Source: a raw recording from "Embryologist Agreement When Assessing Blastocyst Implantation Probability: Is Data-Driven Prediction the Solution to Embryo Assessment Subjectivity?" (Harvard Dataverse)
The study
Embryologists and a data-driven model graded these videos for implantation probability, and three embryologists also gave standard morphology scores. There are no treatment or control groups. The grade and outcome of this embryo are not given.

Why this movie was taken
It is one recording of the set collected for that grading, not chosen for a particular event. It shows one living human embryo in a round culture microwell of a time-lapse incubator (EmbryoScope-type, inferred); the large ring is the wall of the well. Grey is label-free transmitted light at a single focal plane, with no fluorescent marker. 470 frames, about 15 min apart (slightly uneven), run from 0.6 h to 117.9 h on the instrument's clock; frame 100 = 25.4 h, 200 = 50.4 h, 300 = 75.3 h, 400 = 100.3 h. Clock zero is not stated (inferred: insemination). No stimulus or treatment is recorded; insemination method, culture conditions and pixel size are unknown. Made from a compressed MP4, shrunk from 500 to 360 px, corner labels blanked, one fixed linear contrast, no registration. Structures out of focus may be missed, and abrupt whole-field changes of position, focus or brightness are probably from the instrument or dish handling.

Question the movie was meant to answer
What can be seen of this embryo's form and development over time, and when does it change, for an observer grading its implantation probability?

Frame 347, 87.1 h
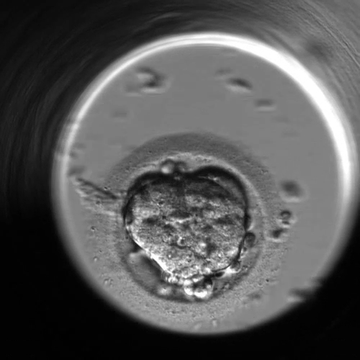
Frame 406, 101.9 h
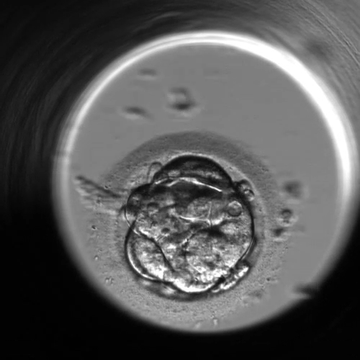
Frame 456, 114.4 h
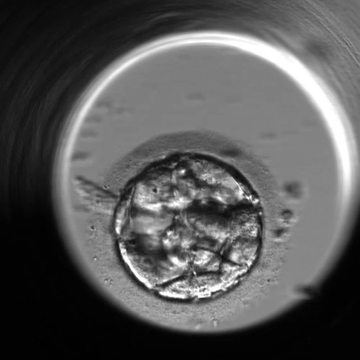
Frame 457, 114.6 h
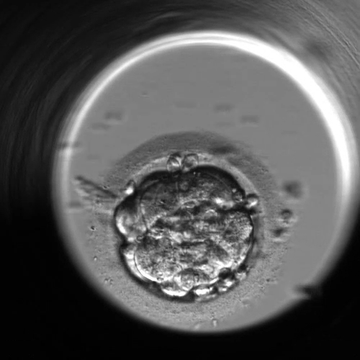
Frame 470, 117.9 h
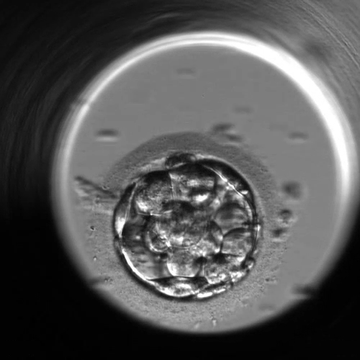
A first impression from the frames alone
The cavity does not refill in one fixed place after fluid loss, and the fluid remains divided. Seen: the first cavity is a single round space near the top at 104.4 h. After it empties, clear gaps reappear at the lower left at 107.6 h. At 114.4 h the clearest space is on the left, and at 117.9 h clear space lies on the left with rounded compartments on the right. Known: in mouse embryos many microlumens form and normally coarsen into one. Inference: each loss may reset this competition, or cell bridges may keep the compartments apart. Several outer regions could then pump, but none keeps a dominant lumen, and this could affect where the inner cell mass settles.

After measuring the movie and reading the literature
Embryo's fluid cavity moved once, then apparently merged
In this one human embryo the fluid space mostly shifted after the first of two losses, its parts then appeared to join around the inner cells, and after the second loss clear space came back on the same left side, so the cavity was neither always moving nor clearly always divided.

Two tests that would decide this could not be run: there is no focal stack to show whether the spaces are continuous, and the movie ends about 3.3 h into the last refill. A third, comparing maps of smooth areas between fillings, failed its control, so the account rests mainly on what is seen in one focal plane.

The first reader saw fluid returning to different places after each loss and staying divided. The main site changed in 1 of 2 refills, and the fluid appeared to merge in the 1 refill recorded to its end.

The well is steady to 0.7 px. The first cavity opens beneath the top dome and, at 104.4 h, has a second lobe at lower left. It empties over about an hour. The lasting second filling is on the left and at upper right, with a septum between. Fine texture, low where fluid replaces granular cytoplasm, agrees: the top window reaches 5.7 in the first cycle and no lower than 10.7 in samples of the second, while left and upper right fall to 7.7 and 6.5. The move was partial, since the upper-right space adjoins the first site and the two maps correlate slightly above rotated copies (r=0.24, maximum 0.20).

At 112.6-114 h the septum shortens to a stub by eye, and the two spaces look like one around a central mass, probably the inner cell mass. Ridge tracing did not confirm this independently. Total collapse follows in one frame. Clear space then returns on the left and the septum near its old place. Late second and third maps agree (r=0.38, maximum 0.25) and first and third do not (r=-0.07), but the test missed a same-site refill in FLJW_1202, and in the third filling the upper-right smooth region is larger than the left one.

Neither of the two comparison embryos that lost and regained fluid moved its cavity. A third, with no full collapse sampled, began with several gaps that joined, so early compartments need no collapse.

The best account is ordinary multi-site cavitation interrupted by two spontaneous collapses. Overlap in a single-plane projection could have produced part or all of the divided look, and is the main rival. Causes, pumping and fluid continuity are untested. The nearest paper opened describes multi-point cavitation in mouse and possible separation of the inner cell mass by collapse and re-expansion in human embryos. What is left is a description of refill sites in one embryo, of low interest. The source paper could not be read.

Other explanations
1. Focus/overlap: one blastocoel throughout, apparently divided by overlying trophectoderm or cells crossing the plane. For: single plane; layout changes between 15-min frames (452-455). Against: a sharp septum stays at x=171-172 in the top row through 449-453. Not excluded; about 0.2 as the main explanation, and it may explain part of the compartments at 470.
2. Collapse resets lumen competition every time. For: the main site differs between cycles 1 and 2. Against: 1 of 2 refills here, and 0 of 2 informative comparison embryos, moved. The mechanism cannot be tested in these movies. About 0.05.
3. Cell bridges permanently keep compartments apart, with no dominant lumen. Against: the cycle 2 septum is lost to view before collapse. For: cycle 3 ends divided. About 0.03.
4. Rotation of the embryo makes a fixed site appear to move. Against: top dome, lower cells and left bulge keep their places through 416-430 (by eye, not tracked). About 0.02.

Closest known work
Nearest: PMC11532623 (passages read), review of monozygotic twinning: multi-point cavitation in mouse resolves to one dominant blastocoel; intermittent collapse and re-expansion can potentially separate the ICM in human embryos (cites Payne 2007, Mio and Maeda 2008, not opened). Left as new: only the description of where fluid returned across two collapses in one human embryo.
PMC8445475 (passages read): theory of microlumens coarsening; pumping favours coalescence and biases position. Same: pockets become one. Differs: model based on mouse, micrometre lumens.
PMC6912163 (passages read): mouse fluid pockets coalesce, then lineages sort. Differs: mouse; the passages read do not follow re-siting after spontaneous collapse.
PMC10546075, PMC6993166 (passages read): human blastocyst collapse/contraction and prognosis. Differ: passages read concern shrinkage and outcome, not cavity site.
PMC10366360 (passages read): cytoplasmic strings crossing the human blastocoel; cites Ebner 2020 on strings and collapse (not opened). Differs: strings in expanded blastocysts, not septa during refilling.

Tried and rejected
Three automatic outlines to measure collapse size: they followed inner edges beneath the dark top dome or included the zona, so areas were discarded. Smooth-area threshold: too noisy to count cavities. Shared-baseline map correlation (cycle 2 vs 3 r=0.54) is inflated by the common baseline; disjoint baselines gave 0.28-0.38. The rotated copies overlap each other, so no p value is claimed. The idea that the first cavity's lower-left lobe or the 424-428 gap fixes the later site was not supported (r=-0.36 and -0.10). Septum ridge tracing was usable only in the top row at 449-453. A focal stack and frames after 117.9 h are not available.

